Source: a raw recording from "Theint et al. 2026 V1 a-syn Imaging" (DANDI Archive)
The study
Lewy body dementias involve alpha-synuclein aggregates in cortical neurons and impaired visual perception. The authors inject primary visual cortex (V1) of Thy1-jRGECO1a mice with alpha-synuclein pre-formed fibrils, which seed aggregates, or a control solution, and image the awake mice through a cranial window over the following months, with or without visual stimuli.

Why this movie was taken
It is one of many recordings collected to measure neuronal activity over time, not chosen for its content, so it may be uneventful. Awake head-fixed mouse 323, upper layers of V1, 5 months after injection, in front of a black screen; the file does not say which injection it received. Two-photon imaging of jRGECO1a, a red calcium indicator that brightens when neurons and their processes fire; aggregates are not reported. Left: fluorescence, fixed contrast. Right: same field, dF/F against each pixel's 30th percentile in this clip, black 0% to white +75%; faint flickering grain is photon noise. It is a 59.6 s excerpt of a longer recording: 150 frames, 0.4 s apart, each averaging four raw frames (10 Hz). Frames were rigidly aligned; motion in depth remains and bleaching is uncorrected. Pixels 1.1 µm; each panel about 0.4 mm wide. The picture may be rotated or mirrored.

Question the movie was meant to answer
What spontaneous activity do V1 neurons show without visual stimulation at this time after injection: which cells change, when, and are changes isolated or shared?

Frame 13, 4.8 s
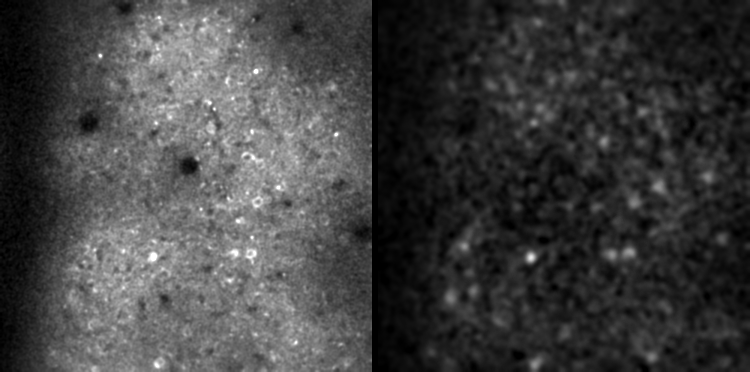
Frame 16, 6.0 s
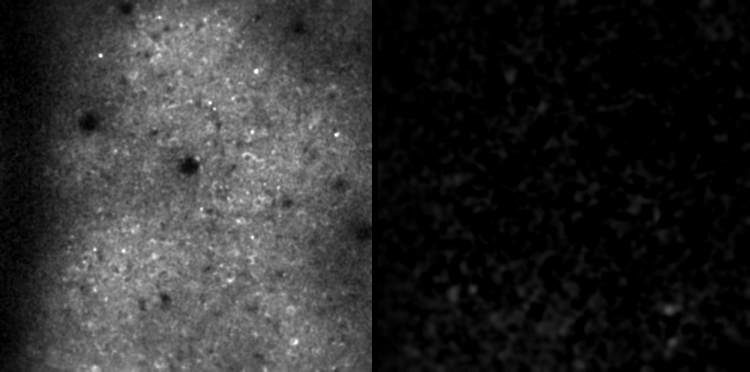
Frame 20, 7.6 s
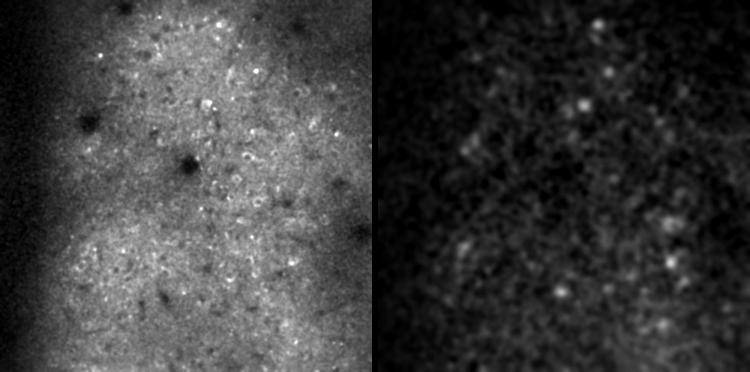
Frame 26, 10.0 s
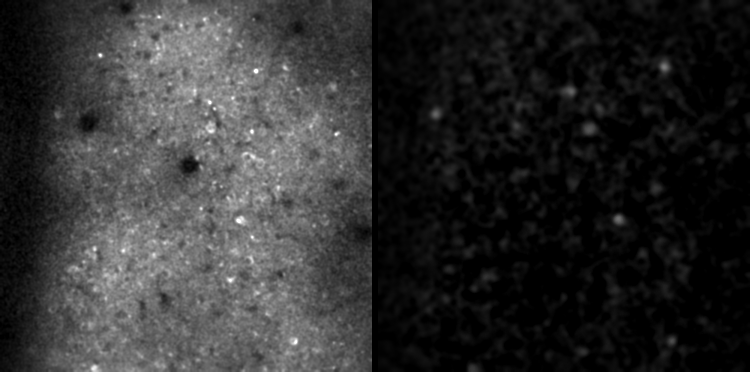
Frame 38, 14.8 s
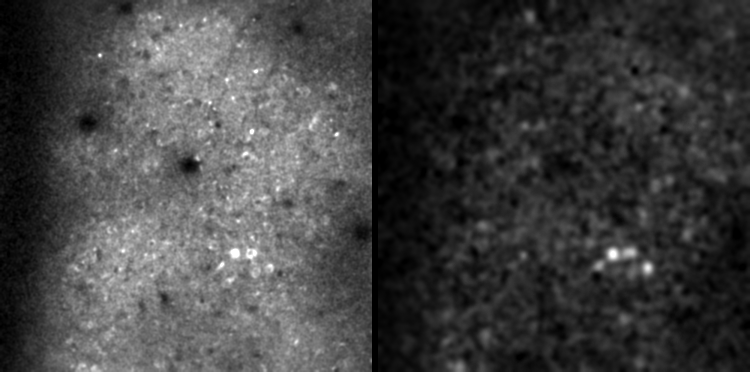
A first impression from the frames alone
The same three neurons lead shared events 54 s apart, and two of them also fire together in the long quiet period. Frames: by position, the three cells that saturate dF/F at 58.4 s match three cells active at 4.8 s. Two of them (about 110 µm apart) are also raised together at 22.0 s over quiet neuropil, and at 54.8 s (one weakly). A fourth soma active at 4.8 s reappears at 54.4, 54.8 and 57.6 s. Each cell also fires without the others at some times (for example 31.2, 40.0 and 28.8 s), so this is partial recurrence. The notes treated these events separately and stressed turnover. Inference: a distributed assembly may be re-engaged both in strong shared events and in a sparse form with little neuropil drive. With more than 200 active spots, some repeats are expected by chance.

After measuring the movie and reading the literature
Same three neurons fire together twice, perhaps by chance
In the visual cortex of an awake mouse facing a black screen, the same three neurons brightened together twice, about 54 seconds apart, but once we allow for how the three were picked, a repeat like this is expected by chance in one or more of the clip's busy moments, so it is not evidence of a re-engaged group.

Seen. In one clip of one mouse, three neurons in upper V1 brighten together at about 4.8 s and again at 58.4 s. Their soma outlines match at both times and each rises well above local neuropil (z 5.3-8.1, then 6.4-15.1). At 58.4 s they are the only three saturated spots in the dF/F panel. A fourth cell also returns as described.

Softer than stated. In neither partial event (0 of 2) are all three active: at 22.0 and 54.8 s one cell is clear, one marginal, one silent. At 4.4-4.8 s other cells are as strong. Without frame 147 the three are weakly correlated (r 0.05-0.24).

Is it a re-engaged assembly? Three tests are missing: the full 10 Hz recording, other sessions of the same cells, and behaviour. Tested as if chosen beforehand, the trio is unusual (two joint episodes, p=0.0045 at z>=4 and 0.023 at z>=3.5; joint frames p<=0.0016). But it was chosen because it stood out at frame 147. Asking only whether that trio is jointly active again at least 10 s away, shuffles succeed 5-11% of the time in the same frame and 39-53% within one frame. Across 25 busy events that predicts 1.3-2.9 same-frame repeats. One repeat is therefore expected.

Across the population, trio recurrence beyond 10 s is not in excess when cell and frame totals are kept (232 against 288 +/- 31). A stricter null, holding each event within 10 s of its true time, leans the other way (189 +/- 29, p=0.08; 0.04 if neighbouring cells are included). This test misses three planted cells (p=0.40) and only begins to see eight (p=0.05). It cannot rule out a small assembly.

Other movies. Two of four analysable movies show clear long-lag recurrence: a second field of this mouse (142 against 44 +/- 8) and a grating movie (1348 against 654 +/- 73), where repeated stimuli are an obvious cause; one is borderline and one null. Depth motion and behavioural state were not examined there. They show the test can be positive, and say nothing on this trio, whose cells could not be matched.

Best explanation, inferred: chance overlap after selection, about 70%; a real assembly 17%; shared drive 10%; motion 3%. Four-frame averaging could merge firings up to 0.4 s apart, and a 60 s excerpt gives only two joint events.

Context. The source preprint could not be opened. Recurring spontaneous ensembles in mouse visual cortex are established (PMC8376248). The injection is not stated, so nothing here bears on alpha-synuclein.

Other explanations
1. A real recurrent assembly including A, B and C: about 17%. For: the uncorrected p values, pair overlaps, and the p=0.04-0.08 local null. Against: selection-corrected chance of 0.05-0.53, A-B r of 0.05 without frame 147, 0 of 2 partial events with all three cells. Not excluded, because power is low.
2. Shared drive from behavioural state or a whole-field event: about 10%. For: frames 13 and 147 are among the brightest (146 and 144 of 150 dimmer); expected triple overlap doubles from 0.10 to 0.20 frames when population rate is used. Against: the trio still exceeds that null when selection is ignored (p=0.00075), and D and E, active at 13, are not at 147. No locomotion or pupil data: untested.
3. Depth motion or neuropil bleed: about 3%. For: axial motion is uncorrected, and image correlation at 147 is at the 5th percentile, though strong activity would also lower it. Against: local rises after neuropil subtraction, lateral shift <=0.4 px, and D, about 16 px from B, is up at 13 but not 147. Not directly excluded: the puncta used as depth markers were unreliable.
4. Different cells at the two times: rejected by footprints.

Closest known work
Nearest, PMC8376248 (opened in passages), Perez-Ortega et al. 2021: awake mouse visual cortex layer 2/3, spontaneous and evoked ensembles that persist across sessions up to 46 days, with core cells, tested against circular shifts. Same: area, awake head-fixed two-photon imaging, spontaneous co-active groups. Differs: GCaMP6, static blue screen, many sessions, ensembles beyond shuffles. Left as new here: nothing established; the jRGECO1a fibril study is a different setting, but this mouse's injection is unknown.
PMC8643497 (opened in passages): striatal fibril seeding, awake somatosensory cortex; pairwise correlations raised during whisking, not in stationary epochs. Same: fibril model, awake calcium imaging. Differs: area, indicator, pairwise correlation and not recurring groups.
PMC11015011, PMC4338011 (openings in search results only): visual cortex ensembles under stimulation and anaesthesia; related only.

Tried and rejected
Correction to my first version: the 'local' shuffle of checks let events drift over many swaps, so it was not local. Checks hold each event within 10 s of its true time, and replace it. I also said that lag or neighbouring cells removed the early excess (353 against 148; 1270 against 424); a check shows it is lag. Trio recurrence at 1.6-9.6 s is far above the local null (1005 against 266 +/- 40), with or without neighbours. This may be cells staying active or re-firing for seconds; it was not examined further and is not the 54 s claim. In fixed 2-frame bins of event peaks the trio coincides once (p 0.11-0.31), a weak test because it splits adjacent frames. Depth-marker puncta had unstable baselines. Cell matching to the 1-month movie failed (best patch correlations 0.25-0.31).

